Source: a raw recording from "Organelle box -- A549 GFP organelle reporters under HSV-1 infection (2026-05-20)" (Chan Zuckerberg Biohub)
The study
Live A549 human lung adenocarcinoma cells, each well carrying one GFP-tagged organelle marker, were left uninfected or infected with mCherry-tagged herpes simplex virus 1 (HSV-1) at MOI 3, and imaged every 3 h on a spinning-disk confocal. The collection covers eight organelle markers.

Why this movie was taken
It is one of 9 fields filmed in the uninfected control well A4, for comparison with infected well B4. No virus was added here. Four panels show one field: top left, GFP-VPS35 (retromer/endosome marker), a maximum projection that may not span the full cell depth; top right, label-free phase, one plane; bottom left, the viral mCherry channel, one plane; bottom right, Hoechst (DNA), one plane. 8 frames at 0, 3, 6, 9, 12, 15, 18 and 21 h, timed from virus addition to the infected wells; 0.349 µm per pixel, each panel about 209 µm wide. Fluorescence has fixed contrast, gamma 0.7, and bright parts can saturate. Bleaching, drift and focus are uncorrected. Cells can move, divide or detach unseen between frames. Fields of one well may overlap and are not independent replicates. The field was not chosen for what it shows.

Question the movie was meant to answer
Without virus, do the VPS35 signal, cell shape and number, and nuclei change over 21 h, and if so how?

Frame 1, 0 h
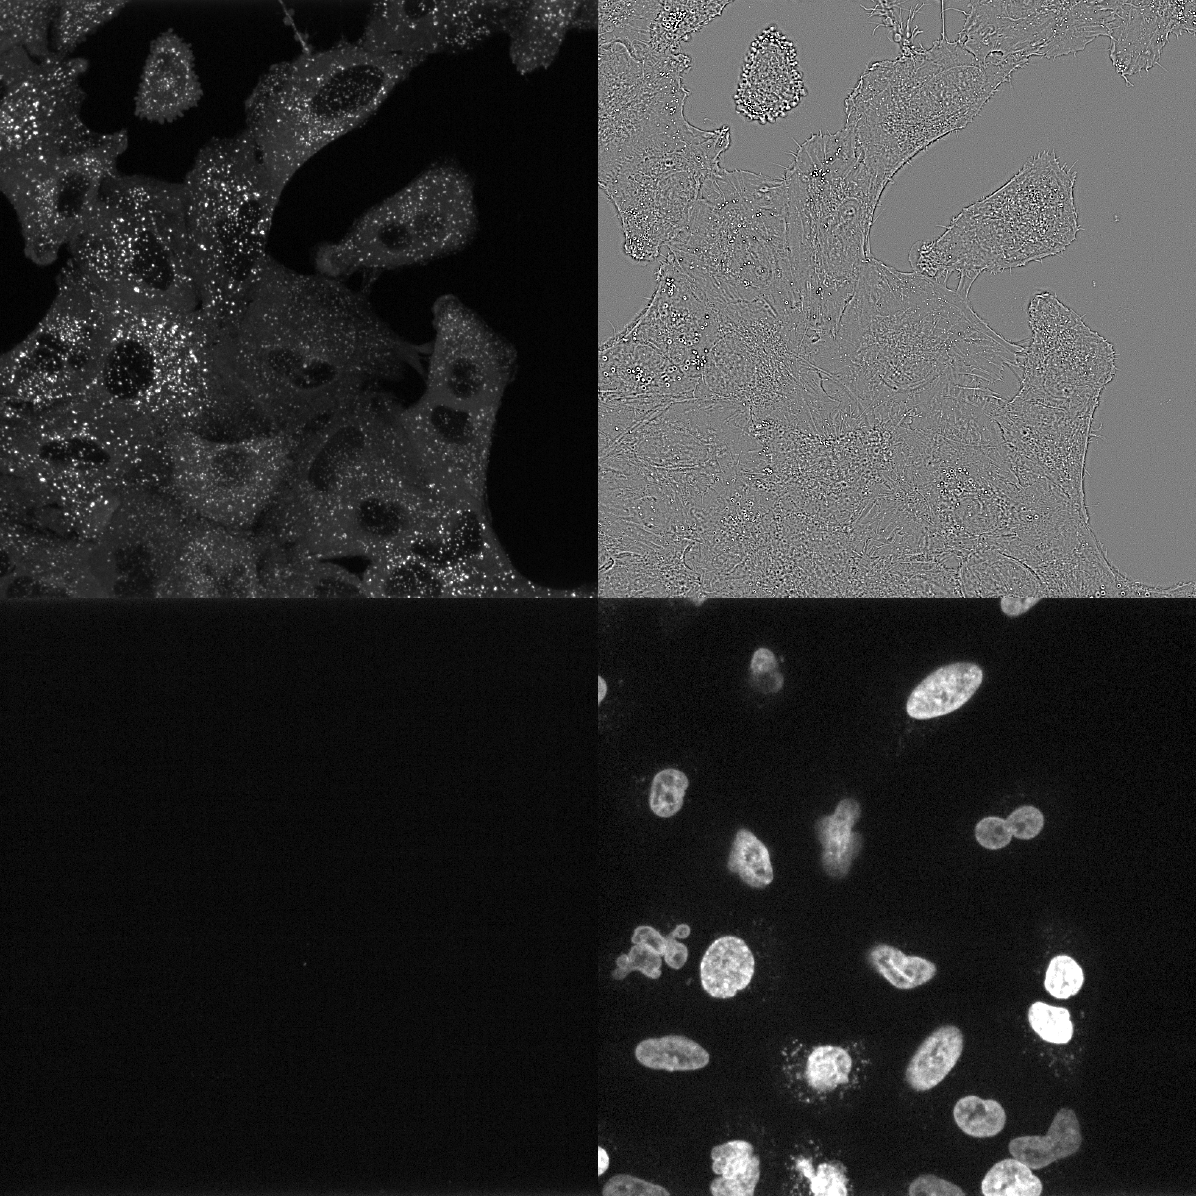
These A549 lung carcinoma cells sort membrane cargo through endosomes, and GFP-VPS35 marks a core subunit of retromer. In other work, retromer assembles on endosomes, with help from Rab7 and SNX3, and returns receptors to the Golgi or plasma membrane instead of letting them reach lysosomes. VPS35 cycles between membrane and cytosol, which fits the pattern here: bright puncta scattered through the cytoplasm over a diffuse haze, with nuclei largely excluded. The well tests how far this system, the cells and their nuclei drift over 21 h without HSV-1, and the essentially dark viral channel fits an uninfected state.

The cells form a well-spread but incomplete sheet, with free edges and thin processes reaching into open space. Retromer loading differs between neighbours: some carry many large, bright puncta and others mostly fine ones, probably reflecting expression level and endosomal state.

Many nuclei are smooth ovals, but others are folded, dumbbell-shaped or split into a cluster of lobes, so irregular nuclei exist here without virus. Probably they reflect faulty mitosis in this aneuploid line. Hoechst specks around a few nuclei could be dye in lysosomes, mitochondrial DNA or ingested debris. One small, isolated, coarsely granular cell with a dim two-part nucleus may be stressed, though a single frame cannot show its fate.

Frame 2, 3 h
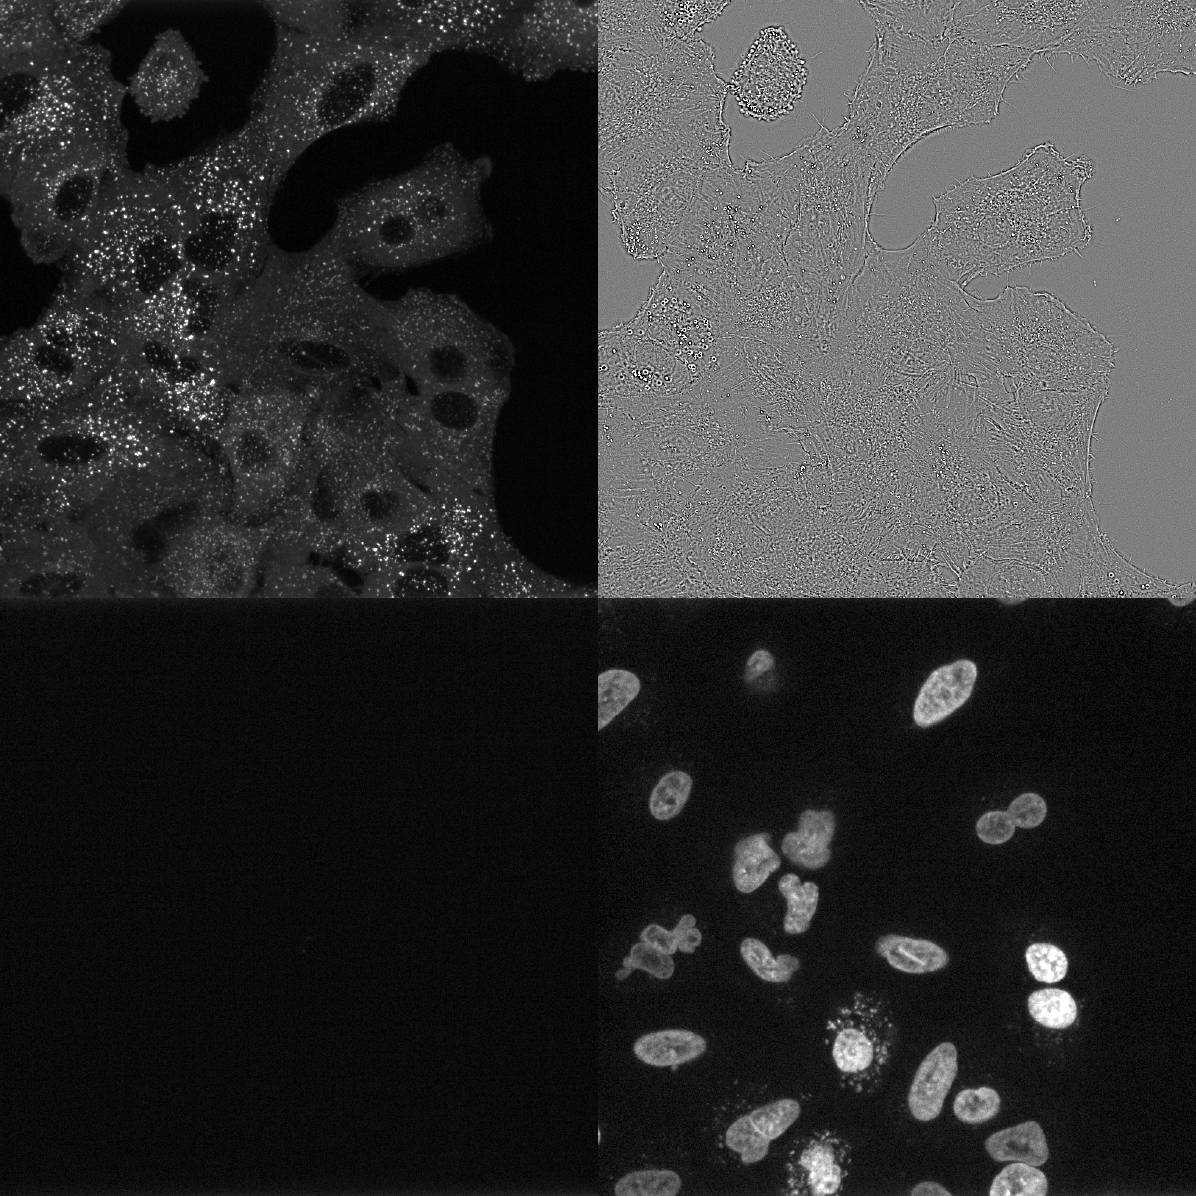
One cell has probably divided. At 0 h it had a single large, round, coarsely speckled nucleus, consistent with late G2. That nucleus is now gone, and two smaller, indented nuclei lie close together near its place, each among bright VPS35 puncta like those of the original cell. Together they hold about 70% of its Hoechst signal, close to the share an undivided neighbour kept, as expected if its DNA was split in two. Mitosis itself fell between frames, but the puncta on both sides suggest both daughters inherited retromer-bearing endosomes. The bent nuclei may still be reshaping early in G1.

Border cells are spreading: the dumbbell-nucleus cell and its neighbour have broadened and flattened, probably through actin-driven protrusion, narrowing the gap between them. The sheet's edge has also reached the small granular cell, which persists.

The dumbbell and multilobed nuclei keep their basic form for these 3 h, which argues against dying nuclei caught fragmenting. The dumbbell looks like two smooth round bodies in contact, so that cell may be binucleate. VPS35 remains punctate over a haze, with no field-wide redistribution, and the viral channel stays dark, so these changes are uninfected behaviour.

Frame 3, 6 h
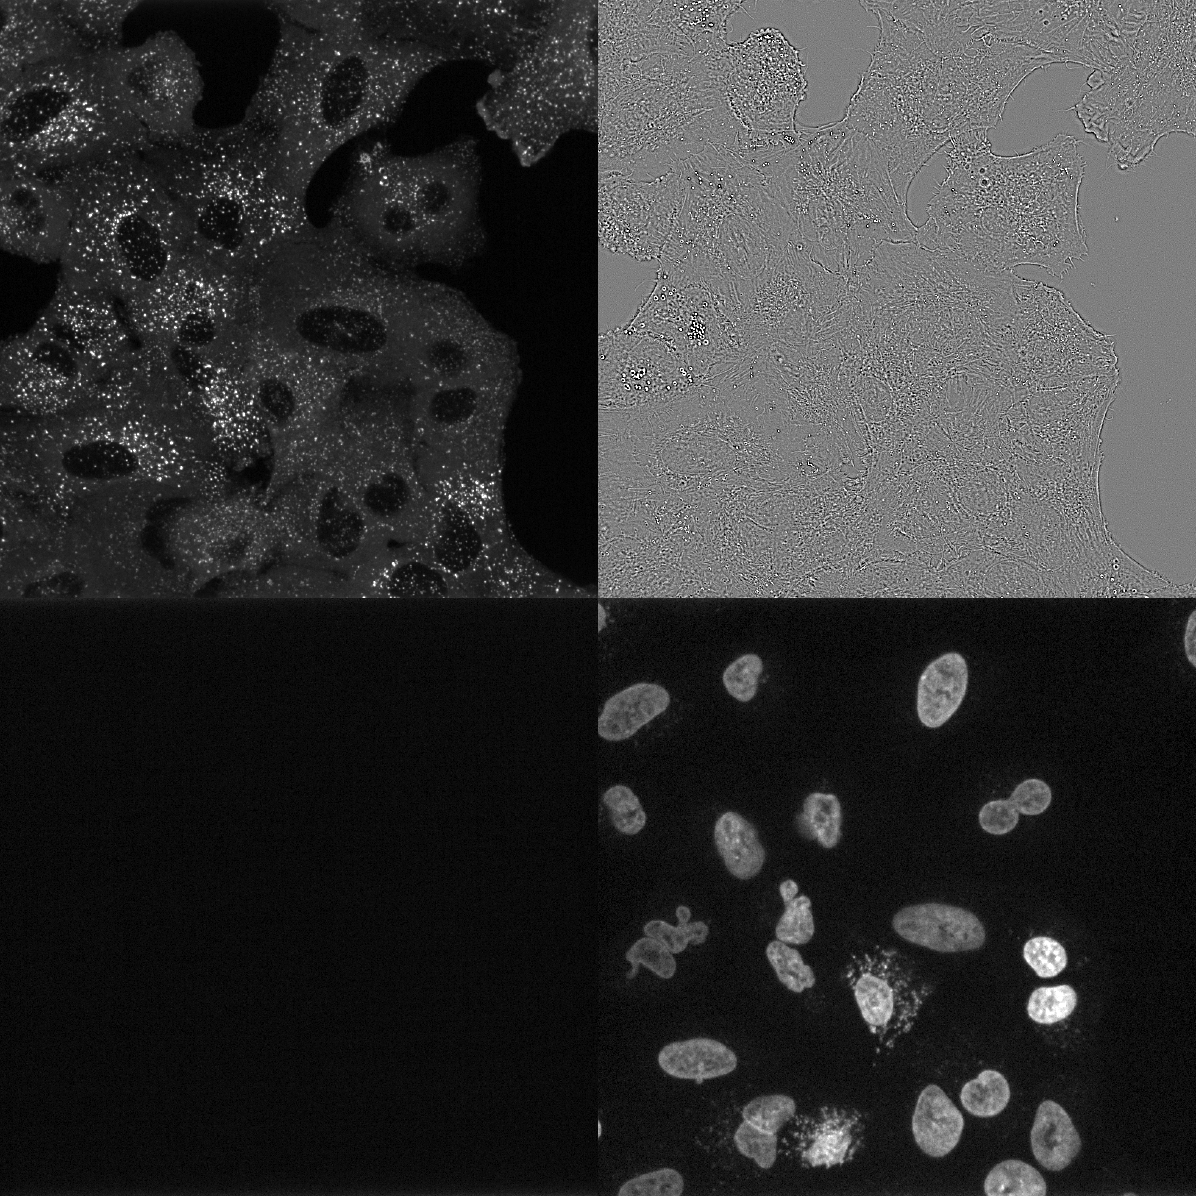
The sheet is closing its gaps by spreading and migration, with no clear new division; cell-free space has fallen from about 32% of the field at 0 h to 19%. The small granular cell has joined its neighbours and flattened, with a kidney-shaped nucleus now clear and its VPS35 haze dimmer, probably because the cell is thinner. It stays granular, but this weakens my suspicion that it was failing. The dumbbell-nucleus cell has extended toward its upper neighbour, and another cell with a ragged leading edge has pushed into the open space from the side.

Some nuclei are flattening too. One creased nucleus is now a broad, smooth oval, its outline grown from about 290 to 460 µm² with little change in total Hoechst signal, probably as cell spreading stretched slack out of its envelope, though a focus change could hide a fold. The two suspected daughters have instead drawn closer until their nuclei touch, and one carries a small bud-like lobe, so they are still reshaping. Two other indented nuclei beside them, already separate cells at 0 h, have moved apart and one has rounded out. Other lobed nuclei persist.

Hoechst specks moved with their cell, favouring cytoplasmic contents over loose debris. VPS35 remains punctate, often clustered beside nuclei, without a shared shift.

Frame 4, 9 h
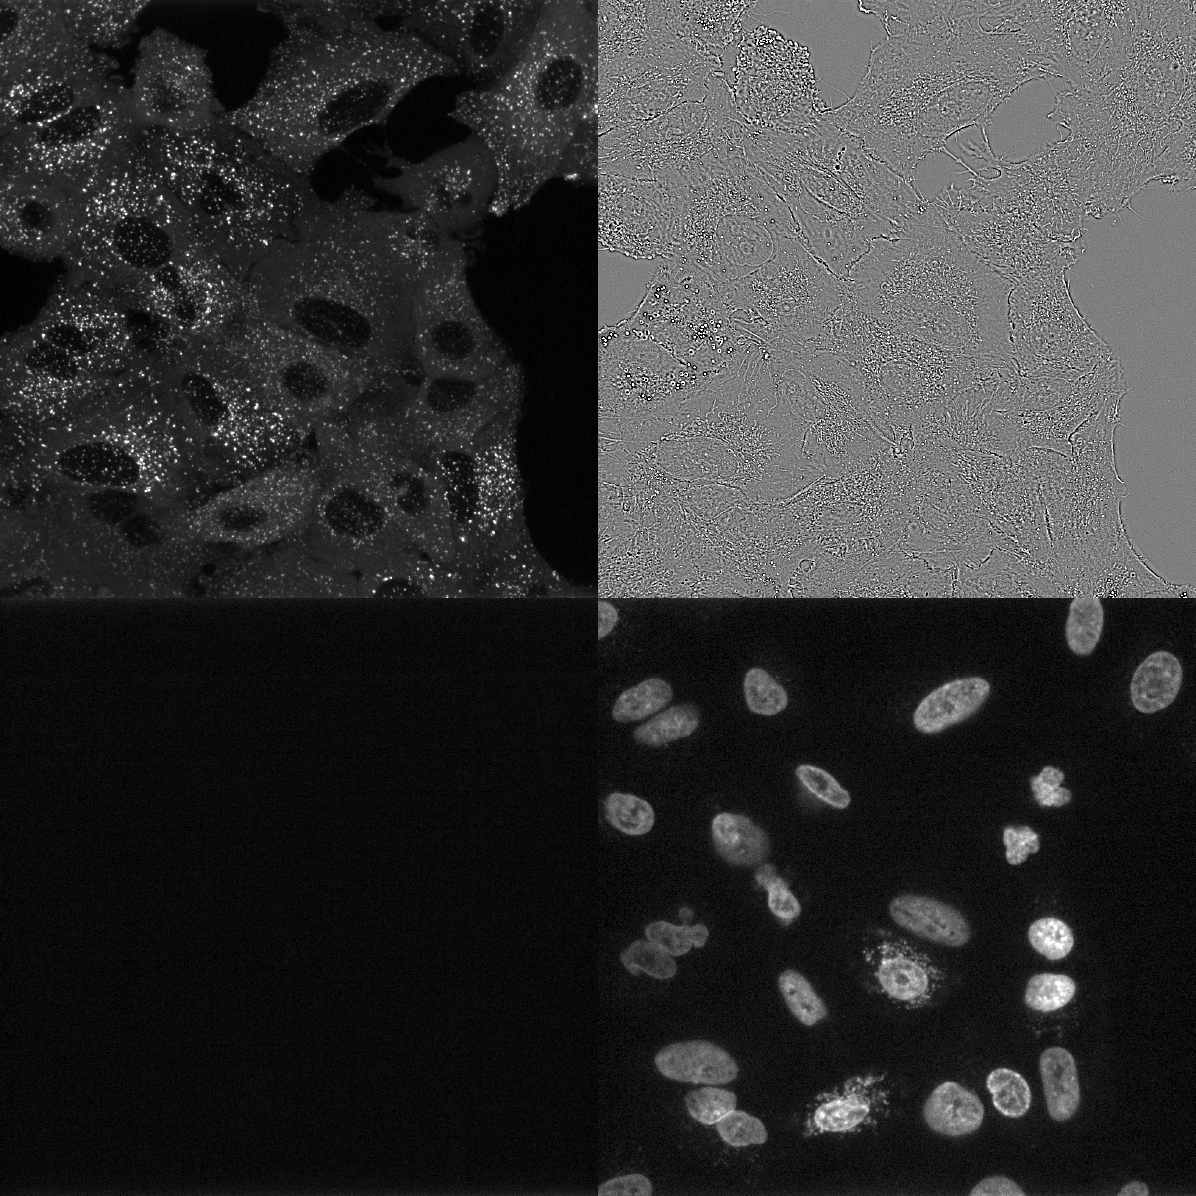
The dumbbell-nucleus cell has probably divided. Its two smooth, joined lobes are gone, replaced by two separate, small, crinkled nuclei with nearly equal Hoechst signal and denser chromatin, as expected when the envelope re-forms around decondensing chromosomes in early G1. The area it covered has shrunk, and thin strands now cross the reopened gap, consistent with mitotic rounding that left retraction fibres. VPS35 puncta lie on both sides, so both daughters probably received endosomes. The lobes, or two nuclei of a binucleate cell, may instead have separated and crumpled without mitosis.

Near the sheet's other border, two smaller ovals occupy the place of one large nucleus, either another division or a neighbour moving in. The cell with the ragged front has carried its nucleus into view, showing whole-cell migration.

The most lobed nucleus persists. Refractile granules, perhaps lipid droplets or vacuoles, have been packed around it since 0 h; they stand out more and reach slightly further now, but a small focus change could do the same, so a build-up is not shown. VPS35 remains punctate without a shared shift, and the viral channel remains dark.

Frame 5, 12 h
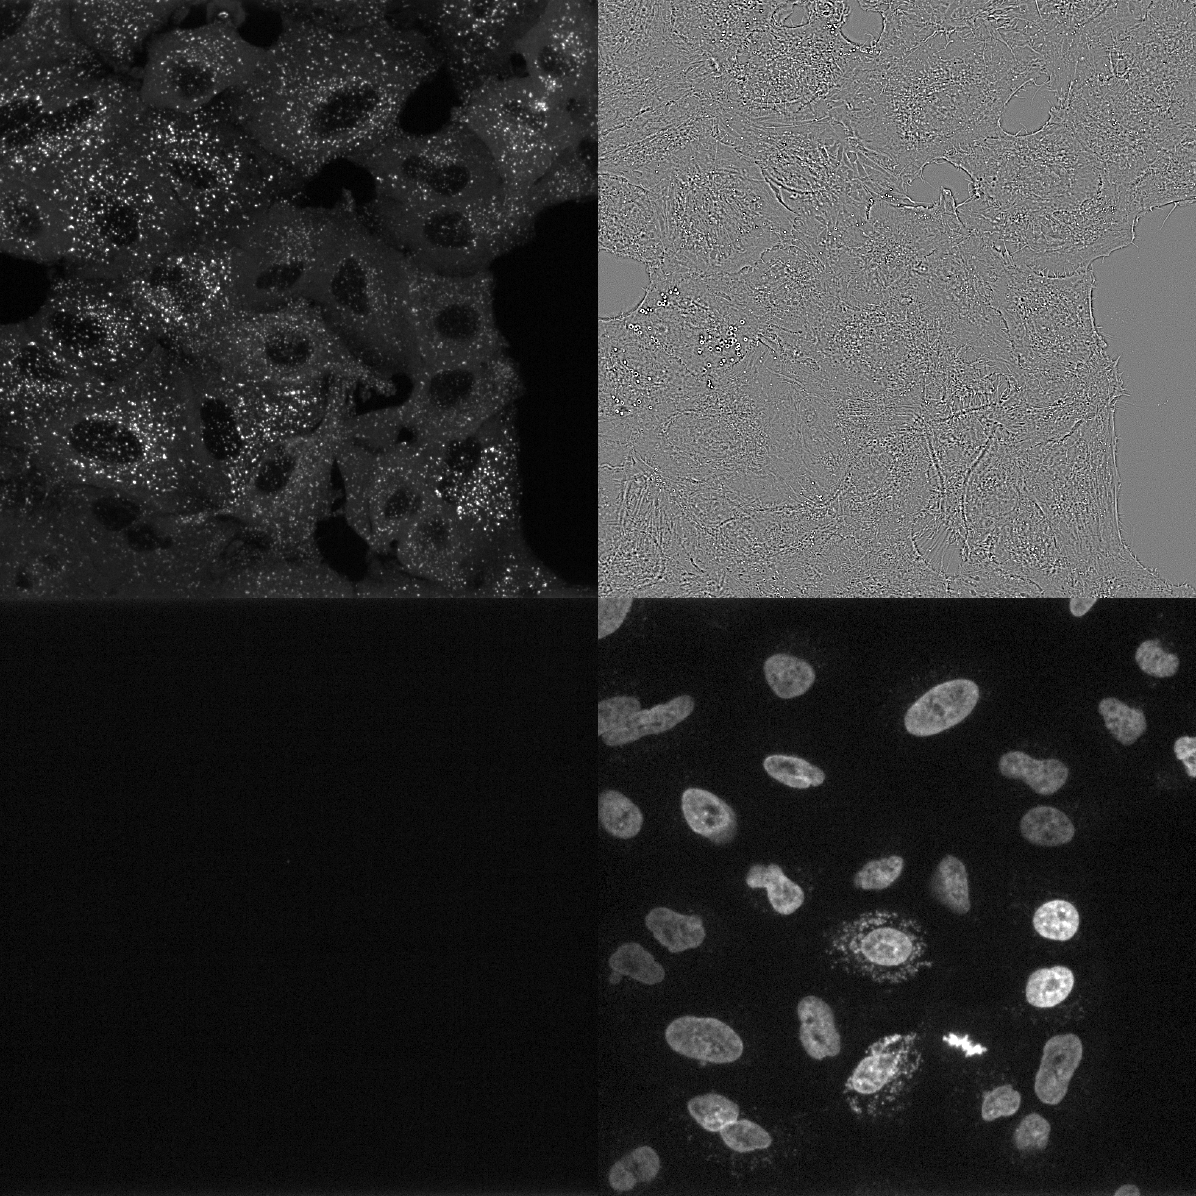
Mitosis is now caught directly: one cell has condensed its chromosomes into a compact, ragged bar of intense Hoechst signal, a metaphase plate seen edge-on or nearly so. It probably came from the large round nucleus that lay about 20 µm away at 9 h and is now missing. New gaps and taut strands around the cell suggest it pulled in from its neighbours while adhesions tethered its edges.

The sheet is proliferating elsewhere too. The large central oval nucleus has given way to two smaller nuclei, both in cytoplasm with the parent's sparse VPS35 signal. Another pair replaces a large oval near the upper free edge, and the kidney-shaped nucleus beside the plate may also have divided. The crinkled pair has enlarged and smoothed, though one nucleus is waisted again, and their cells have respread, strengthening the case for division and early G1.

The lobed cluster now shows two simpler bodies, so its shape is not fixed, unless lobes left focus. VPS35 remains punctate and the viral channel stays essentially dark.

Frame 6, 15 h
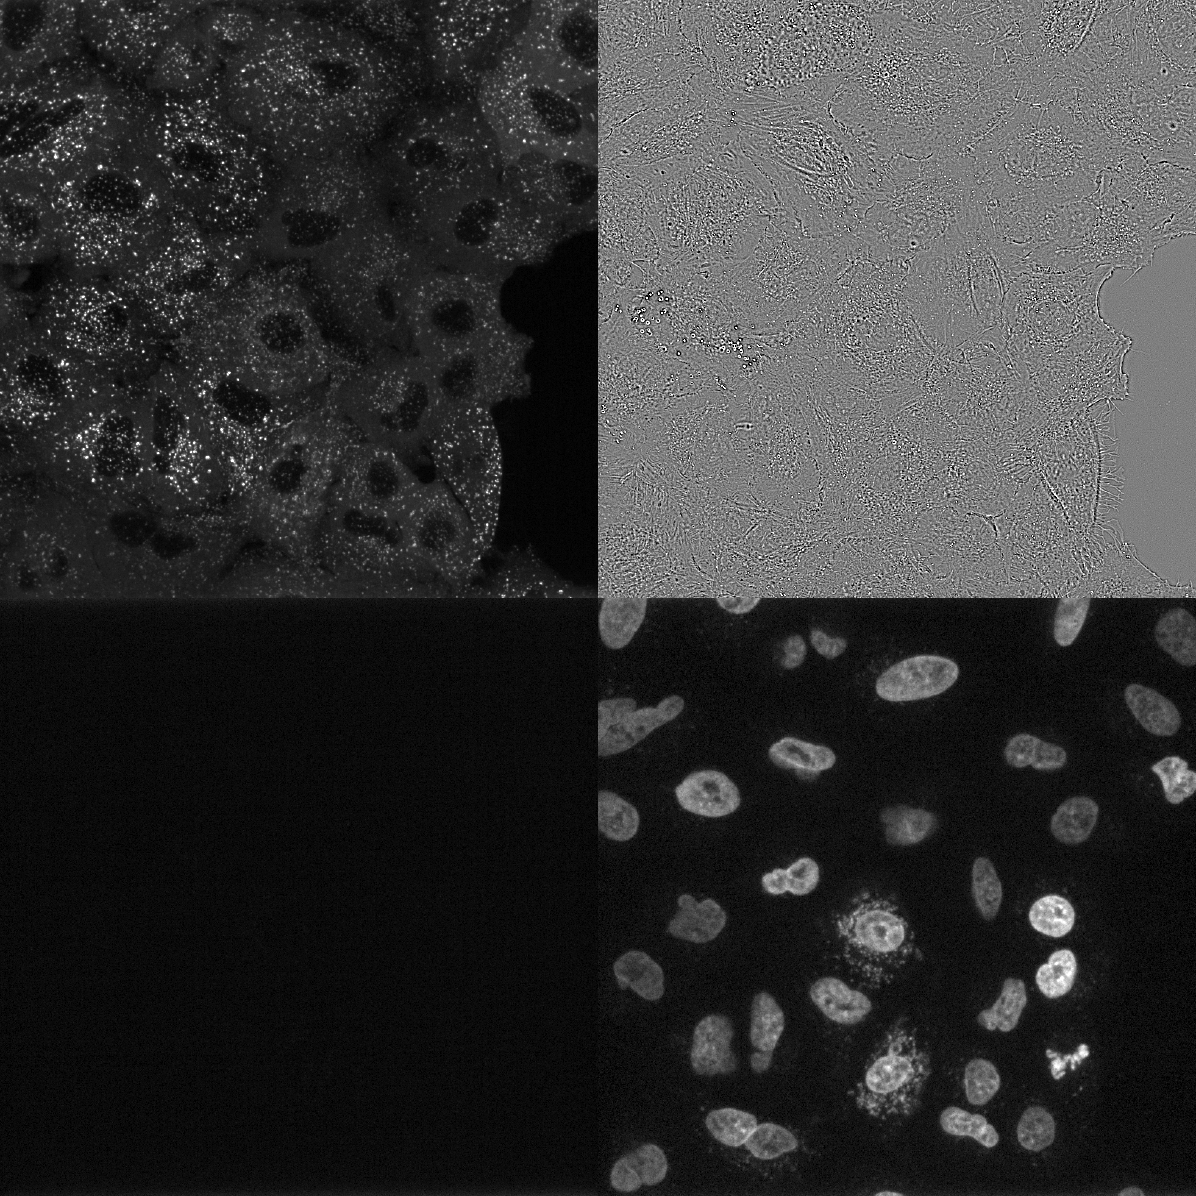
The sheet keeps proliferating, and a second cell is now caught in mitosis. The cell at the free border, which had a large elongated nucleus at 12 h, has condensed its chromosomes into a ragged, branching figure, probably prometaphase before they align. Its VPS35 puncta are scattered where a nuclear void had been, fitting envelope breakdown, and fine fibres fringe its outer margin, probably retraction fibres left as it pulled in.

The metaphase plate has gone and its neighbourhood has gained nuclei, including lobed ones expected early in G1, so that cell probably completed division. The large oval nucleus in the VPS35-rich cells has probably divided too: two smaller nuclei replace it, both among bright puncta. Near the top, a small, dim pair replaces one nucleus, probably another division.

The cells have closed nearly all the internal gaps by spreading as well as dividing, leaving the large border space. VPS35 remains punctate in interphase cells and the viral channel remains dark.

